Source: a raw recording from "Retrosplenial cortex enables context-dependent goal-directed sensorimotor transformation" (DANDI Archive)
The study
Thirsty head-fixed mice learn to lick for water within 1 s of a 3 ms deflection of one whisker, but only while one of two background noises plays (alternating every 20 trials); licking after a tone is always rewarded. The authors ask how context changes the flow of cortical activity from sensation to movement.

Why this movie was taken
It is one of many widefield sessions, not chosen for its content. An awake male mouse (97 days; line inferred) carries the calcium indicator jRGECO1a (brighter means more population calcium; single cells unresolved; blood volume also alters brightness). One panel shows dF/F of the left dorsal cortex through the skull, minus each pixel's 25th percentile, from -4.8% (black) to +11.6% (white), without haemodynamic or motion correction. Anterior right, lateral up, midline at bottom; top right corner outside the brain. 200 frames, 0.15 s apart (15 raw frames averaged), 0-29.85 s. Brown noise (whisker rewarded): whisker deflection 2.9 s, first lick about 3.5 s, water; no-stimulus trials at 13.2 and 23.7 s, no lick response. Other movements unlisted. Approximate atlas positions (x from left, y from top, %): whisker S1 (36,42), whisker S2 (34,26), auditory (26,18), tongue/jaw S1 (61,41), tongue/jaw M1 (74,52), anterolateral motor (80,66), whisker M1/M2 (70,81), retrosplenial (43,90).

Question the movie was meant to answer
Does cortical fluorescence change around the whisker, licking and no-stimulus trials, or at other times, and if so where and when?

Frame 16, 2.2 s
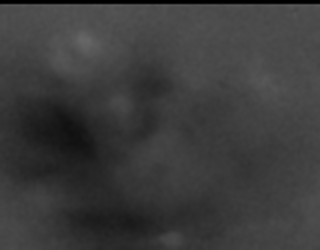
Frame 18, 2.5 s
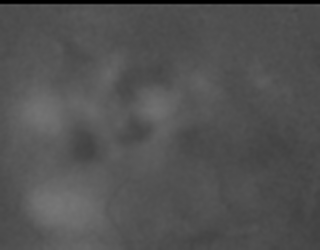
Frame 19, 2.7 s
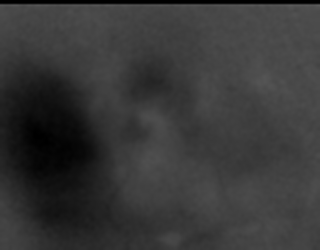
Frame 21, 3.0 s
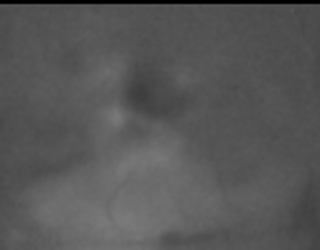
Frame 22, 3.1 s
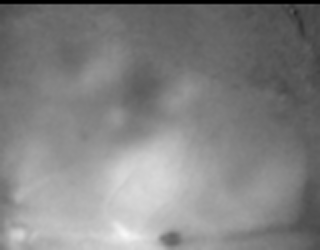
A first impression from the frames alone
The alternate-frame posterior rhythm fits about 3 Hz better than an aliased 5 Hz rhythm. Seen: in two bouts (about 1.7-2.9 s and 17.4-19.4 s) visual and retrosplenial cortex fall and rebound by several percent, mostly on alternate frames. First-bout troughs near 1.65, 1.95, 2.25 and 2.7 s are 0.30-0.45 s apart. Follows from sampling: at 0.15 s per frame a steady 5 Hz rhythm would alias to about 1.7 Hz, repeating every four frames, and averaging would cut it to about 30%. Strict alternation needs a true frequency near 3.3 Hz, or near 10 Hz cut to about 20%. This corrects the notes' preferred reading. Established: 3-5 Hz membrane-potential oscillations occur in visual cortex of awake mice, and mice can also breathe at about 3 Hz. Inference: a large, area-restricted rhythm of about 3 Hz comes and goes, once just before a successful whisker trial. Cardiac signal near 10 Hz would alias to the right period but should be far too small and not confined to these areas.

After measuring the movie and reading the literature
Brief fast flicker in mouse visual/retrosplenial cortex
For about two seconds at a time, the back of this mouse's cortex (probably visual plus posterior retrosplenial areas) brightens and dims several times while the front changes far less; this resembles bouts already described in mice, and the movie is too coarse in time to tell a 3 Hz from a 4 Hz rhythm, or to prove it is a rhythm.

Twice in this clip the posterior cortex of an awake mouse, probably visual plus posterior retrosplenial cortex, dims and rebounds by several percent within single 0.15 s frames. Bout 1 (frames 11-21) precedes the whisker stimulus; bout 2 (frames 116-130) follows no listed event. Fast power rises over 20 times its median, beyond all 500 surrogates; the two areas are nearly in phase, and whisker motor cortex shows about a sixth of the amplitude or less. Edges barely move and nothing clips. The observation stands, 2 of 2 bouts.

What is untested comes first for the interpretation: the raw 100 Hz frames and face video are needed for frequency, breathing and behaviour, and neither is here.

A neural origin is well supported, not proven. Fast posterior bouts occur in 3 of 4 other calcium movies (2 of 3 other mice; none in PB174) and not in the single tdTomato control, whose fast signal lies at the skull edge, vessels and midline. Posterior dominance holds in only 4 of those 7 bouts; in the other three, tongue/jaw S1 is comparably active.

The frequency argument is half right. A steady 5 Hz rhythm is disfavoured: its alias explains 3-10% of variance. But alternation is not strict, and fits give 2.65-2.94 Hz with often wide intervals. Sampling folds at 3.33 Hz, so 3.7-4.0 Hz would give the same samples. The data cannot choose 3 over 4 Hz.

Nor is a rhythm shown. A free sinusoid fits white noise as well in bout 1 (p=0.375) and marginally worse in bout 2 (p=0.045). Averaging cannot create a posterior patch, but it folds frequencies, and simulated aperiodic activity averaged likewise often fits a sinusoid as well, though it seldom alternates this much. The short excerpt also limits counts.

The likeliest account is the known one. PMC12894671 describes spontaneous 5-Hz bouts in visual cortex with similar retrosplenial oscillations, and none of note in barrel or motor areas, by voltage imaging. PMC7758730 describes behaviourally modulated 3-6 Hz power in widefield calcium. Here bouts coincide with low slow visual signal (rho -0.51), a relation not reproduced in the other mice and reversed in one. What is left as new is the indicator, the task and possibly a lower frequency.

The passages of the source paper that I searched do not report it: pre-stimulus correlation only, no visual seed, no spectra. Its enforced no-lick window makes a quiet-state bout before a trial unremarkable, so one bout before one hit carries no weight. Low interest: real signal, known kind, frequency undetermined.

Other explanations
1. Irregular up/down switching without a spectral peak: about 30%. For: 2- and 3-frame intervals; sinusoid fits not clearly above noise. Against: more alternation than the aperiodic simulation usually gives. Not excluded.

2. True 3 Hz (the reader's choice) rather than about 3.7-4 Hz: indistinguishable after folding at 3.33 Hz. The reader's premise of strict alternation is not met.

3. Steady 5 Hz: disfavoured; the alias at 1.67 Hz explains 3-10% of variance.

4. About 9.5-10 Hz (heartbeat, whisking): under 5%. Averaging keeps a gain of 0.21-0.22, so the true amplitude would be about 10%, implausible for slow jRGECO1a (established knowledge, inference).

5. Respiration-locked neural or blood signal: 5-10%. For: 2.8 Hz is a plausible breathing rate. Against: not widespread in these bouts, absent in the control. No respiration trace: untested.

6. Motion, stray light or haemodynamics: under 5%. The control's fast signal sits at the skull edge, vessels and midline, not in posterior patches; edges barely move in the bouts. Only one control movie, and no correction was applied.

7. Epileptiform activity: under 5%. Known in some GCaMP6 lines (PMC5604087, abstract only); untested here, no electrophysiology.

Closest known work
PMC12894671 (opened), the nearest: cortex-wide voltage imaging with haemodynamic correction in awake mice. Spontaneous 5-Hz bouts in V1 (median 0.025 per s, median 540 ms), with similar retrosplenial oscillations; none of note in barrel or motor cortex. Same: the pair of areas, the bout form, weak frontal signal. Differs: voltage not jRGECO1a, untrained mice on a treadmill, a 4.8-5.2 Hz detector; here fits give 2.7-2.9 or 3.7-4.0 Hz, bouts last about 1.5-2 s, two in 30 s. Left as new: only the calcium-indicator and task setting, and possibly a lower frequency (unproven).

PMC7758730 (opened): widefield calcium 3-6 Hz power, higher before misses. Same: band, method, pre-stimulus quiescence. Differs: global, strongest behavioural effect in somatomotor cortex.

PMC5444194 (Einstein 2017) and PMC8815448 (Nestvogel & McCormick 2022): tried, not available; known only through PMC12894671: 3-5 Hz V1 oscillations, tied to the thalamocortical loop.

PMC8018737 (abstract only): familiar stimuli induce 5-Hz V1 oscillations.

PMC5368652, PMC5915406 (abstracts only): respiration-coupled prefrontal (1-5 Hz) and brain-wide rhythms; these bouts are not widespread.

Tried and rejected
Whole-frame flash, clipping and edge motion: rejected. 5 Hz alias and exact Nyquist alternation: poor fits. Sinusoid-versus-noise test: did not establish rhythmicity. Simulation of averaging: aperiodic activity alone can produce equally good sinusoid fits, though seldom this much alternation. Posterior restriction as a general rule: fails in 3 of 7 other bouts; my earlier statement that it repeats only in the same mouse was too narrow, since 2 of 3 PB173 bouts are posterior-dominated. General link to low slow activity: not reproduced beyond PB178. Spiral-wave precedent search: nothing closer.

